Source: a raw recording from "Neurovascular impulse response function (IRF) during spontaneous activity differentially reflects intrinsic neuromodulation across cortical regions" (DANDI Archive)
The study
The authors image the dorsal cortex of awake, head-fixed mice through a wide-field microscope during spontaneous activity, and ask whether the coupling between neuronal activity and blood vessels depends on neuromodulation and arousal, and whether it differs across cortical regions.

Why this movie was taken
It is one of many resting recordings, not chosen for its content, so it may be uneventful. Female Thy1-jRGECO1a mouse with a norepinephrine sensor; no stimulus. Four simultaneous panels show the same single hemisphere (front up, midline right), brighter meaning more: 1) neuronal calcium (jRGECO1a dF/F); 2) norepinephrine (GRAB-NE dF/F); 3) total hemoglobin change (blood volume); 4) deoxyhemoglobin change. Frames are processed change from baseline, lightly smoothed, two averaged per frame (about 0.2 s), 0 to 37.4 s, with fixed contrast per panel. Single cells are not resolved; black is outside the mask; scale not recorded. In panels 1-2, vessel outlines or dimming as vessels dilate can be artefacts. No motion or bleaching correction was added. Pupil (run median 0.32 of eye diameter) was about 0.39-0.41 at 9-13.5 s and 0.39-0.46 at 21-30 s, otherwise 0.31-0.35; whisking stayed low (0.04-0.10; run maximum 1.00).

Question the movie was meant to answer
How do calcium, norepinephrine and hemoglobin signals vary over time and across the cortex, and how do they relate to each other and to pupil size?

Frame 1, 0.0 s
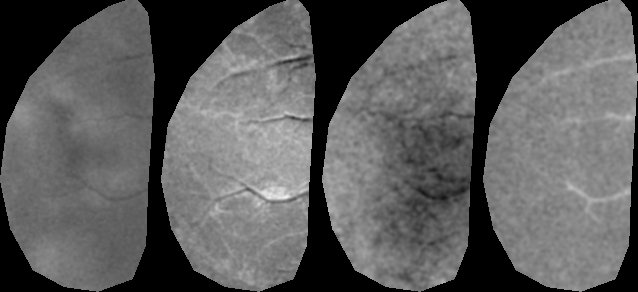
The cortex of this awake mouse is in quiet rest, with blood volume unevenly distributed. Thy1-jRGECO1a reports pooled calcium activity in excitatory neurons, mainly pyramidal cells, while GRAB-NE reports extracellular norepinephrine, released in cortex by locus coeruleus axons. In other work, active neurons and their partner cells relax arteriolar muscle, so blood volume rises within about a second or two and inflowing oxygenated blood washes out deoxyhemoglobin. Norepinephrine can oppose this by constricting vessels, and its release tends to accompany pupil dilation. The recording asks how these influences combine as arousal drifts, and whether regions differ.

The pupil is small and whisking low, consistent with low arousal. Neurons show only weak, broad differences in calcium, slightly higher in lateral and posterolateral cortex, with no strong wave. Total hemoglobin is reduced in medial central-to-posterior cortex but not along the lateral edge. Deoxyhemoglobin is fairly even in tissue but raised along branches reaching the midline, probably veins carrying less oxygenated blood. GRAB-NE is somewhat higher centrally and medially, overlapping the low blood volume; norepinephrine may be constricting vessels there, but less hemoglobin absorption could also brighten the sensor. One frame cannot establish which came first.

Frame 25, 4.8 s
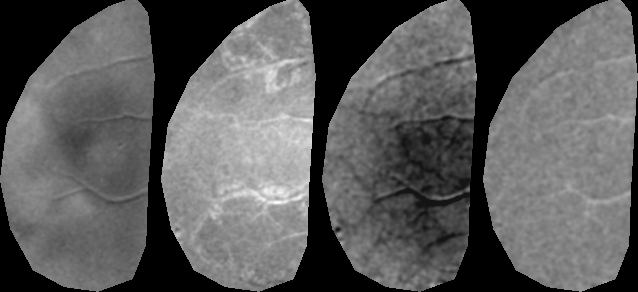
The cortex stays in quiet rest, with small pupil and low whisking, but oxygenated blood returns briefly across the hemisphere. Anterolateral neurons flare at 0.4-0.6 s, followed by lateral neurons at about 0.8-1.6 s. Calcium then dips widely near 2.4 s, as deoxyhemoglobin peaks in tissue and along the midline-draining branches, and rises again anterolaterally and laterally by 3.2-4.0 s. Part of the broad dip may be optical, because deoxyhemoglobin absorbs red jRGECO1a light. By about 3.4 s blood volume has recovered to baseline laterally but stays below it medially, while deoxyhemoglobin has fallen by about 3 uM, with the anterior branch now below tissue, which fits fresh arterial inflow washing through to the veins. By 4.8 s both have reversed.

The lag suits neurovascular coupling to the first anterolateral and lateral flares, but the surge reaches well beyond those neurons, so a global vascular oscillation may contribute. Medial central cortex keeps the lowest blood volume and, by 4.8 s, weak calcium.

GRAB-NE falls as blood volume rises and brightens as it drops. With a steady pupil, changing hemoglobin absorption could explain this as well as norepinephrine release. The light-dark vessel edges suggest slight brain movement.

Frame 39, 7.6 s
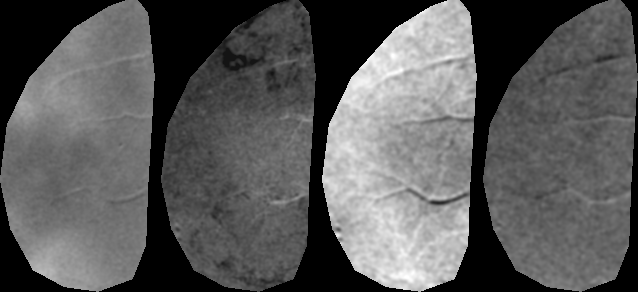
A second hemisphere-wide surge of oxygenated blood arrives, about 4 s after the first, so the cortex is probably in a slow vascular oscillation at low arousal. Until 6.6 s, blood volume stays low medially while deoxyhemoglobin climbs in tissue and midline-draining veins, as expected when oxygen extraction outpaces inflow. Between 6.6 and 7.6 s blood volume rises steeply in all regions almost together, with medial central cortex slightly behind and still the lowest. Tissue deoxyhemoglobin falls by 7.2 s while the veins remain high; by 7.6 s the anterior vein has dropped below tissue but the posterior vein still carries an excess, consistent with arterial blood washing downstream.

Pyramidal neurons in anterolateral cortex fall quiet at 5.4-5.8 s, the deepest part of a wide calcium dip, then lateral neurons flare at 6.2-6.4 s, about 1 s before the surge. This fits neurovascular coupling, though the flow response is again much broader than the flare. Calcium is up posterolaterally at 7.6 s.

GRAB-NE drops within a second, mirroring blood volume, with the pupil still small. Reduced norepinephrine could relax vessels, but such speed and matching pattern favour hemoglobin absorption.

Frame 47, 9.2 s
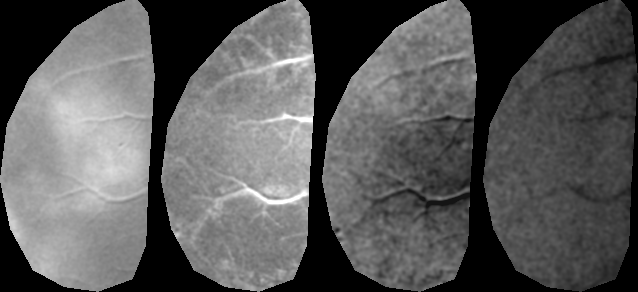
The second surge ends and the cortex appears to shift toward higher arousal, with neurons activating as blood leaves the tissue. Blood volume peaks near 7.8 s, then falls, slowly at first and steeply between 9.0 and 9.2 s, most in medial central cortex and the midline-draining vessels. The posterior vein drops below tissue deoxyhemoglobin from 7.8 s and is clearly low by 8.2 s, as oxygenated blood reaches it.

Calcium flares focally in anterolateral cortex from 7.8 s, strongest at 8.2 s, then rises broadly across central and medial cortex at 9.2 s, as the pupil begins dilating. GRAB-NE climbs from about 8.4 s, so norepinephrine release is plausible and could help constrict vessels. Its brightest signal, however, traces the emptying vessels, which suggests reduced absorption. The last drop, with deoxyhemoglobin low too, seems too abrupt for constriction alone; a systemic pressure change or vein compression may contribute, whereas the vessel edges shift no more than during quiet rest.

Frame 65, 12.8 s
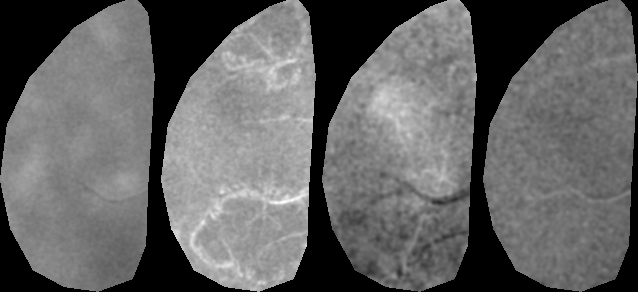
The cortex now shows regional neurovascular coupling, with arousal probably raised as the pupil stays dilated. Neurons in a band from anterolateral to medial central cortex fire strongly together at 9.6-9.8 s, ease by 11.0 s, fire again at 11.4-11.8 s and return near baseline by 12.8 s. The band may include sensorimotor areas, although whisking stays low. Blood volume begins rising at its anterolateral end by 9.8 s and fills much of the band by 10.6-11.0 s, and deoxyhemoglobin is lowest just after, at 11.2-11.4 s and most of all in medial central cortex, fitting arteriolar dilation about 1 s after firing. Medial central cortex thus recovers from its earlier low blood volume, then gives some of it back during the second burst.

Posterior cortex, outside the band, loses blood volume from about 11.2 s as GRAB-NE recovers from a dip at 10.8-11.0 s. GRAB-NE near 10.6 s is about 1% higher than it was at the same mean blood volume near 3-4 s, so absorption alone does not explain it, and real norepinephrine release is likelier. Norepinephrine may be constricting vessels broadly while local activity overrides it. The looping outlines could be narrowing pial arteries, though absorption still affects them.

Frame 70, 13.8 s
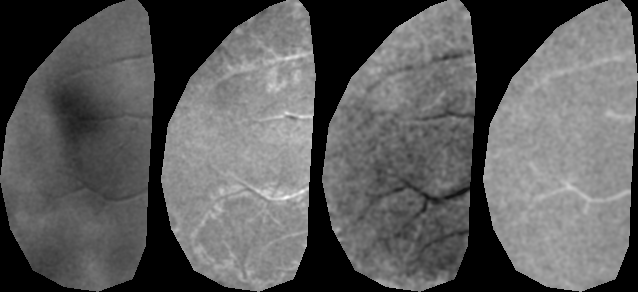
The activity-driven blood supply to the band ends, and the tissue runs down its oxygen as pyramidal neurons there fall quiet together. Calcium, near baseline at 12.8 s, drops along the band from 13.0 s and is deepest in anterolateral cortex at 13.8 s. A brief lateral flare at 13.6 s shows the silence is regional. Rising deoxyhemoglobin absorbs red jRGECO1a light and could dim the whole field, but it rises almost evenly across tissue, so it does not readily explain this focal dip; a synchronized down state is possible.

Blood volume in the band falls mainly from 13.0 to 13.4 s, too soon for the deepest dip to be the cause. It more likely follows the end of the second burst near 11.6 s. Deoxyhemoglobin rises across tissue and in the midline-draining veins and their tributaries, although these veins lose total hemoglobin, so they must be losing more oxyhemoglobin.

Tissue GRAB-NE changes little as the pupil shrinks after about 13.5 s. Its arterial loops fade posteriorly while vein outlines sharpen, probably vascular artefact.

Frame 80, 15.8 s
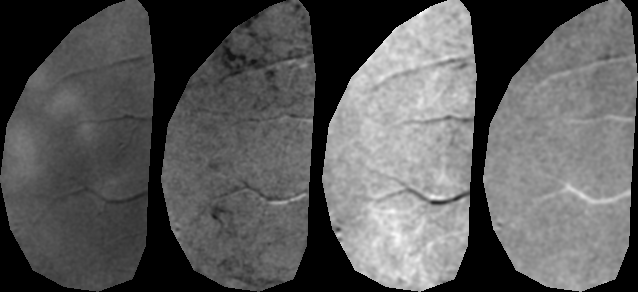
Neuronal silence spreads from anterolateral into lateral cortex, and then arterial blood refills the whole hemisphere. Pyramidal calcium falls in two separate patches, anterolateral and lateral, at 14.4 s; they merge at 14.6 s while calcium dips across the whole hemisphere. By 14.8 s lateral cortex is still at its lowest, while an adjacent strip of cortex is already active. Activity reaches a central patch at 15.2 s, and lateral and anterolateral neurons rebound by 15.8 s. This sequence fits a down state, deepest laterally, ending in a rebound. Deoxyhemoglobin absorption probably adds to the broad dimming, but it changes too evenly and slowly to make the patches.

Deoxyhemoglobin climbs to a peak near 14.8-15.0 s as oxygen extraction outpaces inflow. Blood volume recovers first anteriorly and posteriorly by 15.2 s, then everywhere between 15.4 and 15.8 s. No calcium flare precedes this refill in posterior cortex, and the surge also fills recently silent lateral cortex, so a global oscillation probably drives it.

GRAB-NE falls as blood returns, and dark branching patches replace some bright arterial loops, suggesting arterial dilation. With the pupil small, norepinephrine withdrawal is plausible, but absorption also explains the dimming.

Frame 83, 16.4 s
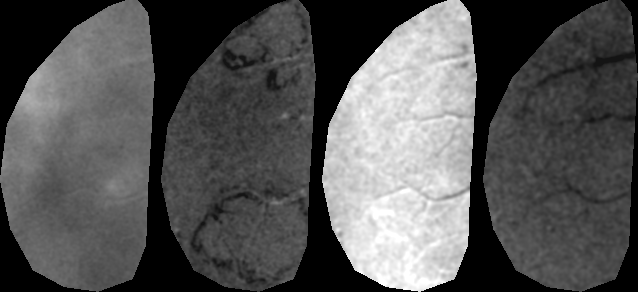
The arterial surge now washes through to the veins, while pyramidal calcium recovers from its dip toward baseline. Blood volume climbs across the hemisphere, highest in posterior cortex, and tissue deoxyhemoglobin falls steadily. Midline-draining veins lose their contrast with tissue by 16.2 s, the anterior one already lower, and all are below it by 16.4 s. They are regaining total hemoglobin, so oxygenated blood is replacing depleted blood. So rapid a change across the hemisphere suggests a systemic pressure or vascular contribution.

The broad calcium recovery, still slightly below baseline at 16.4 s, runs with the loss of deoxyhemoglobin, which absorbs red jRGECO1a light, so it is partly optical. Foci at the anterolateral edge and in medial cortex near the posterior vein at 16.2 s are more likely neural. They follow the onset of refilling and cannot have started it.

GRAB-NE falls to a low at 16.2 s, then partly recovers in tissue while blood volume stays high. Dark loops along presumed arteries fit dilation; with the pupil small, norepinephrine withdrawal remains possible but unproven.

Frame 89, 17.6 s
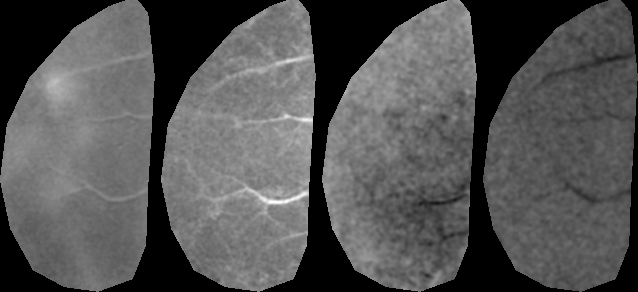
The vascular oscillation turns back toward constriction, and arterial supply retreats from medial cortex while lateral cortex keeps more of its blood. Total hemoglobin falls from 16.4 s and steepens after 17.2 s, ending lowest in medial central-to-posterior cortex. Deoxyhemoglobin stays low and creeps up in tissue only late, so the blood lost is mainly oxyhemoglobin. The veins stay below tissue, the posterior one remaining low until about 17.4 s before its contrast fades, as expected when washout trails supply.

The medial posterior calcium focus faded by 16.8 s without protecting that region, so local coupling is overridden there. Lateral neurons are more active, which may help hold blood volume up. A focal anterolateral flare at 17.4-17.6 s is too recent to explain this.

GRAB-NE brightens and its dark arterial loops vanish, fitting arterial narrowing. Norepinephrine could contribute, but the small pupil and mirrored timing favour falling absorption. Vessel edges in total hemoglobin reverse around 17.0 s, suggesting slight brain movement.

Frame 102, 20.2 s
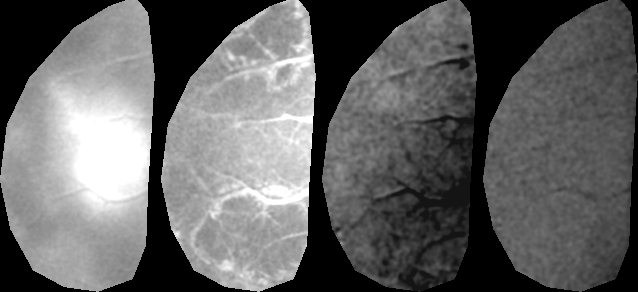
Pyramidal neurons in medial central cortex erupt into the strongest activity so far, probably as arousal begins. Calcium there is low at 18.4-19.0 s, while anterolateral and then lateral neurons flare weakly. A small focus appears at the region's anterolateral border at 19.8 s; at 20.0 s activity covers central and anterolateral cortex, and by 20.2 s its centre has moved posteromedially and medial central cortex is saturated. Absorption cannot explain this: at 18.0 s blood volume also fell steeply without any such rise. The site may be limb or trunk sensorimotor cortex, so body movement is possible despite little whisking.

Blood volume partly recovers by 19.8 s, then plunges at 20.2 s, most along the medial veins and posteriorly. Deoxyhemoglobin, back near baseline from 18.0 s, dips by about 1 uM, so oxygen use is not yet outrunning supply. As at 9.2 s, a burst coincides with abrupt emptying, too early for the usual flow response; vein compression or a pressure change may contribute, since vessel edges show no unusual shift.

GRAB-NE brightens along arterial loops at 18.0 and 20.2 s, mirroring blood loss. Norepinephrine release is more plausible at 20.2 s, just before the pupil dilates, but is not separable from absorption.

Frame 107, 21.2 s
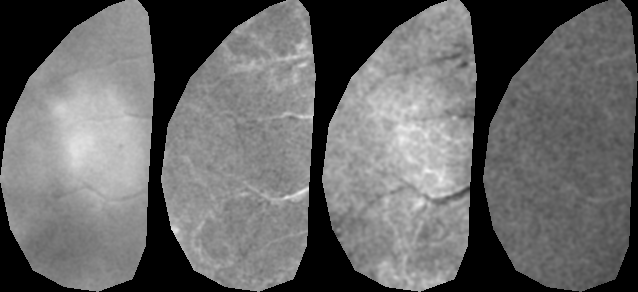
Medial central cortex now receives a local arterial supply matched to its burst, the clearest neurovascular coupling so far. Pyramidal calcium stays saturated there at 20.4 s, declines through 20.6-20.8 s and has halved by 21.0 s, while activity persists mainly along the region's anterolateral and lateral border at 20.8-21.2 s. Firing may have moved outward while the core stopped, although sensor decay also shapes this tail.

Blood volume recovers broadly from 20.6 s, then rises most over the burst site at 21.0-21.2 s, where fine branches stand out, probably dilating arterioles. Medial central blood volume gains about 2.5 uM within 0.8 s, about 1 s after the burst, which fits coupling on top of the rebound. Tissue deoxyhemoglobin stays about 1 uM below baseline and edges up slightly, so supply still covers oxygen use; the midline-draining veins remain low in total hemoglobin and show no fresh washout. The rapid refilling elsewhere suits recovery from a brief mechanical or pressure disturbance.

GRAB-NE stays high medially until 20.8 s although blood is already returning, which favours some real norepinephrine release. It then falls as the pupil dilates and blood volume climbs, so absorption probably contributes to that decline.

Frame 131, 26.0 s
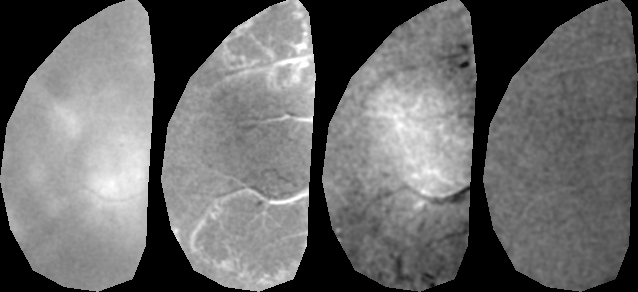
Arousal now coexists with a centre-surround blood supply: the active band takes blood while the rest of the cortex loses it. Pyramidal neurons in the band burst repeatedly, at 21.4-21.8, 22.6-23.0, 24.2-24.4 and 25.4 s, and are quietest at 23.8 s. The 25.4 s burst lights anterolateral and medial central cortex together; by 26.0 s the anterolateral end has eased but medial activity persists.

Blood volume over medial central cortex is high by 21.4-21.8 s and stays concentrated along branching vessels until about 23.4 s, while deoxyhemoglobin falls to its lowest at 22.2-23.0 s in tissue and veins, showing oxygenated washout. At 24.4 s blood volume dips with the burst, especially in the veins, again suggesting a pressure change or compression; it refills the band by 25.2-26.0 s. This time deoxyhemoglobin drifts back toward baseline, so oxygen use probably offsets more of the supply.

Posterior cortex is depleted from about 22.2 s as GRAB-NE brightens along anterior and posterior arterial loops, while branches in the band darken at 22.8 and 26.0 s. With the pupil dilated, tissue GRAB-NE is higher than blood volume predicts, so norepinephrine is probably constricting surrounding arteries while local activity dilates those in the band, although absorption exaggerates this contrast.

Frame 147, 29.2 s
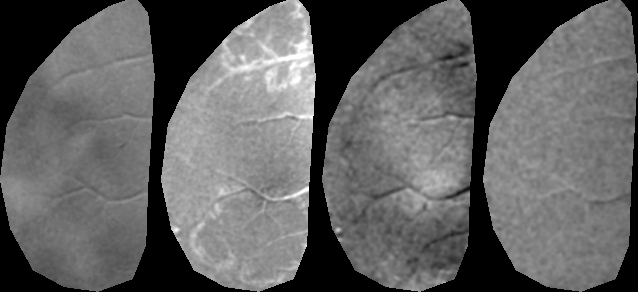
Arousal stays raised, but medial central cortex gets a smaller, shorter-lived blood supply for its next burst. Before it, at 26.4-26.6 s, blood volume rises hemisphere-wide, including posteriorly, so the centre-surround pattern was only transient. Deoxyhemoglobin falls to a low at 27.2 s, in tissue and midline-draining veins, showing oxygenated washout.

Pyramidal activity begins at the posterior edge at 27.0 s, appears beside the posterior vein at 27.2 s and peaks in medial central cortex at 27.6 s, with only a weaker anterolateral focus. By 28.6 s the core is quiet, but an arc of calcium remains along its lateral border, supporting outward spread as at 20.8 s, though absorption in the blood-filled core could accentuate it. Blood volume dips just after the burst, recovers modestly over the medial site to a peak at 28.8 s, then falls by 29.2 s as calcium drops broadly and deoxyhemoglobin rises past baseline.

GRAB-NE, dim during the 26.6 s surge, is already bright again by 27.4 s and stays so to 29.2 s. With the pupil dilated, norepinephrine may be curtailing the response, but falling absorption also contributes; reversing vessel edges suggest movement.

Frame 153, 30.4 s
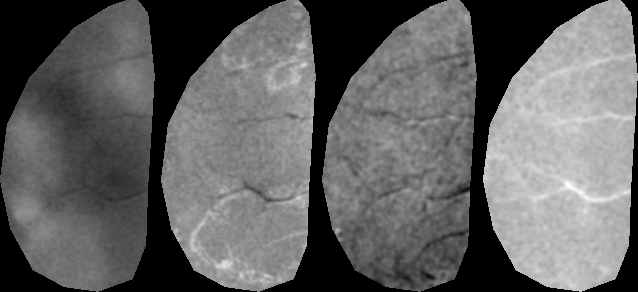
Arousal is ending much as it did near 13.8 s: pyramidal neurons in the active band fall quiet together while the tissue depletes its oxygen. Calcium drops first anterolaterally at 29.4-29.6 s, then in the medial central core, and the two join into a silent band by 30.0 s. Lateral neurons stay active, and by 30.2 s an anteromedial patch joins them, so the silence is regional, again suggesting a down state.

Deoxyhemoglobin climbs steadily in tissue and brightens the posterior vein by 29.6 s, although total hemoglobin changes little beyond the fading medial supply. Deoxygenated blood is therefore replacing oxygenated blood, probably because flow falls below oxygen demand. The medial core lags in this rise until about 29.8 s, consistent with residual hyperemia.

GRAB-NE dims across tissue and anterior arterial loops without a matching rise in blood volume. As the pupil constricts at about 30 s, falling norepinephrine is plausible, although the posterior loop persists, probably partly a vascular artefact.

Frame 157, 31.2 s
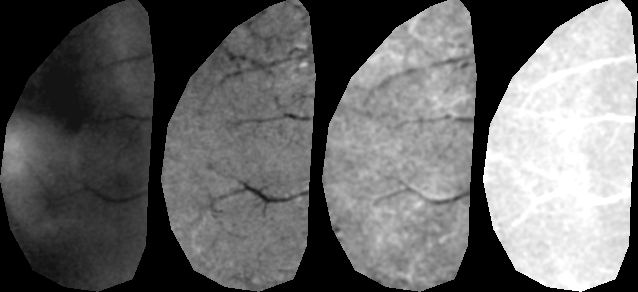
The cortex reaches the deepest oxygen depletion so far, then its arteries begin to reopen. Deoxyhemoglobin rises steeply from 30.6 s and nears the display ceiling in tissue and veins by 31.0-31.2 s, most strongly in central cortex. Total hemoglobin stays low until 30.8 s, then recovers across the hemisphere, with fine branches standing out anteriorly by 31.2 s. Oxygenated inflow has probably restarted, but not yet washed out the depleted blood.

Pyramidal silence contracts to an anterolateral focus at 30.8 s, then deepens and spreads by 31.2 s beside a sharp lateral flare. Absorption may explain some of the broad dimming, but not this opposed pair, so a regional down state is likelier. Refilling precedes the strongest flare and extends well beyond it, favouring a global oscillation, as near 15 s.

GRAB-NE arterial loops fade by 31.0 s and become dark branches anteriorly, fitting dilation. With the pupil now small, norepinephrine withdrawal could be releasing constriction, though vascular absorption alone could produce these dark branches.

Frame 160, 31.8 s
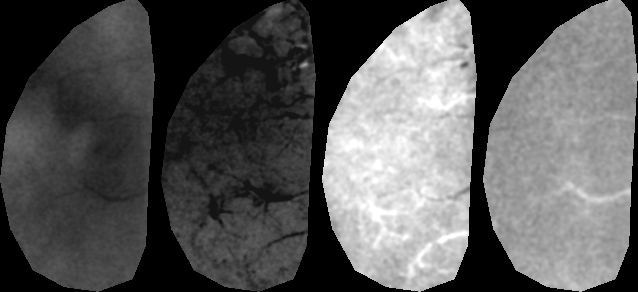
The arteries open hard after the oxygen depletion, and fresh blood floods the hemisphere in about half a second. Total hemoglobin climbs steeply from 31.4 s, most along anteromedial and posterolateral branches and a posterior loop. These are distinct from the veins high in deoxyhemoglobin, so they are probably dilating pial arteries. Tissue deoxyhemoglobin falls fast; the anterior vein has nearly lost its excess by 31.8 s, while the posterior vein still carries depleted blood, awaiting washout.

The lateral calcium flare fades and a small focus appears beside the anterolateral silent patch at 31.8 s. That patch is shrinking but still well below baseline, so the down state is only beginning to lift. The fall in deoxyhemoglobin, which absorbs red jRGECO1a light, may account for some of this recovery. The lateral flare may contribute to supply, but this refill is far broader, favouring a global dilation.

GRAB-NE drops first along anterior arteries, then across tissue, to very low levels. With the pupil small, norepinephrine withdrawal could be relaxing arteries, but the artery-shaped, mirrored pattern shows that absorption contributes heavily.

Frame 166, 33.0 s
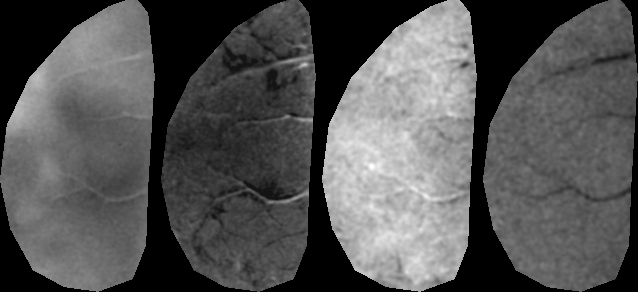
The refill peaks near 32.0 s, and oxygenated blood then washes through the veins as arterial supply eases. Tissue deoxyhemoglobin keeps falling; the anterior vein drops below tissue from 32.0 s and the posterior vein from 32.2-32.4 s. Total hemoglobin in the posterior vein becomes slightly raised as tissue blood volume declines, so oxygenated blood is moving downstream. By 33.0 s blood volume stays higher laterally than in medial central cortex.

Lateral pyramidal neurons fire in shifting foci from 32.0 s, with a strong anterolateral-edge flare at 33.0 s. An adjacent anterolateral patch stays relatively quiet, so its down state has not fully ended. The wider calcium rise may be neural, but veins brighten as they lose deoxyhemoglobin, so absorption probably contributes.

GRAB-NE recovers as blood volume falls and its dark posterior arterial branches fade, fitting partial arterial narrowing. With the pupil small, this is no clear evidence of norepinephrine release.

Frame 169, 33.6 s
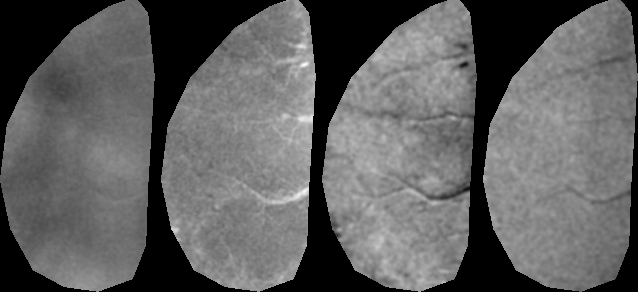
A wave of pyramidal activity probably crosses from anterolateral toward medial central cortex, leaving silence behind it, while blood leaves the whole hemisphere. The calcium flare moves off the anterolateral edge into lateral cortex by 33.2 s and reaches a central focus at 33.4 s; by 33.6 s a weaker patch occupies medial central cortex and the former flare site is quiet. The down state has therefore shifted outward, not simply persisted. Falling absorption could brighten the medial patch, but not produce the silent edge.

Blood volume drops most steeply after 33.2 s, deepest in medial central cortex and the midline-draining veins, which lose their earlier excess. Deoxyhemoglobin stays low until 33.4 s, then rises slightly above baseline by 33.6 s as the veins' washout contrast fades, so the loss is mainly oxyhemoglobin. Such rapid venous emptying again suggests a pressure change or compression alongside arterial narrowing.

GRAB-NE rises tissue-wide and brightest along emptying vessels. With the pupil small, lower absorption is the likelier cause, though norepinephrine release cannot be excluded.

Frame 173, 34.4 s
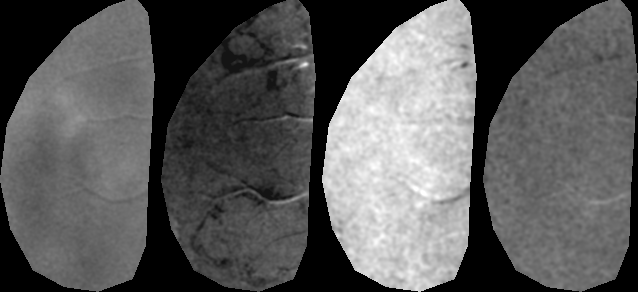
The arteries reopen within a second, flooding the hemisphere with oxygenated blood before the veins have recovered. Total hemoglobin climbs steadily from 33.8 s and is very high nearly everywhere by 34.4 s, while the posterior vein near the midline is still low at 34.2 s. Tissue deoxyhemoglobin peaks only modestly near 33.8 s, then falls, leaving the posterior vein above tissue as washout lags. Unlike the refill at 31 s, this one follows no deep oxygen depletion, so depletion is not required; a global vascular oscillation fits better.

Pyramidal neurons end their anterolateral silence with a focal flare at 34.2 s, which weakens and extends toward central cortex by 34.4 s. Hemoglobin changes almost evenly across the field and could not brighten one spot, so this is probably neural rebound. It follows refilling, although the flare near 33 s could have contributed.

GRAB-NE falls steeply, darkest along anterior branches and the posterior arterial loop, fitting dilation. With the pupil small, absorption probably dominates; norepinephrine withdrawal remains unproven. Paired vessel edges suggest slight movement.

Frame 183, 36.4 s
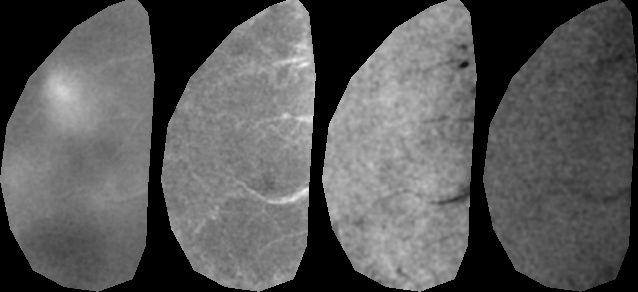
The arterial surge completes its washout and then recedes, while an anterolateral group of pyramidal neurons fires repeatedly. Total hemoglobin peaks near 34.8 s, and all three midline-draining veins fall well below tissue deoxyhemoglobin by 35.0 s, with the posterior vein gaining total hemoglobin as oxygenated blood arrives. Supply drops quickly between 34.8 and 35.4 s, then more slowly, most in medial cortex and veins. Tissue deoxyhemoglobin, lowest at 35.2 s, returns toward baseline by 36.0 s but falls again by 36.4 s, so oxygen use is not yet outrunning delivery.

Lateral neurons are active at 35.0 s beside a quiet anterolateral patch. A flare there at 35.4 s weakens by 35.8 s, returns stronger at 36.0 s, shrinks at 36.2 s and recurs at 36.4 s as posterior calcium dips. Such opposed changes argue against absorption. As the global supply declines, blood volume over the flare site falls less, ending about 0.4 uM above the hemisphere mean at 36.2-36.4 s, which fits modest local coupling about 1 s after the first flare.

GRAB-NE brightens and its dark arterial branches vanish by 35.4 s, fitting arterial narrowing. With the pupil small, absorption explains this at least as well as norepinephrine release.

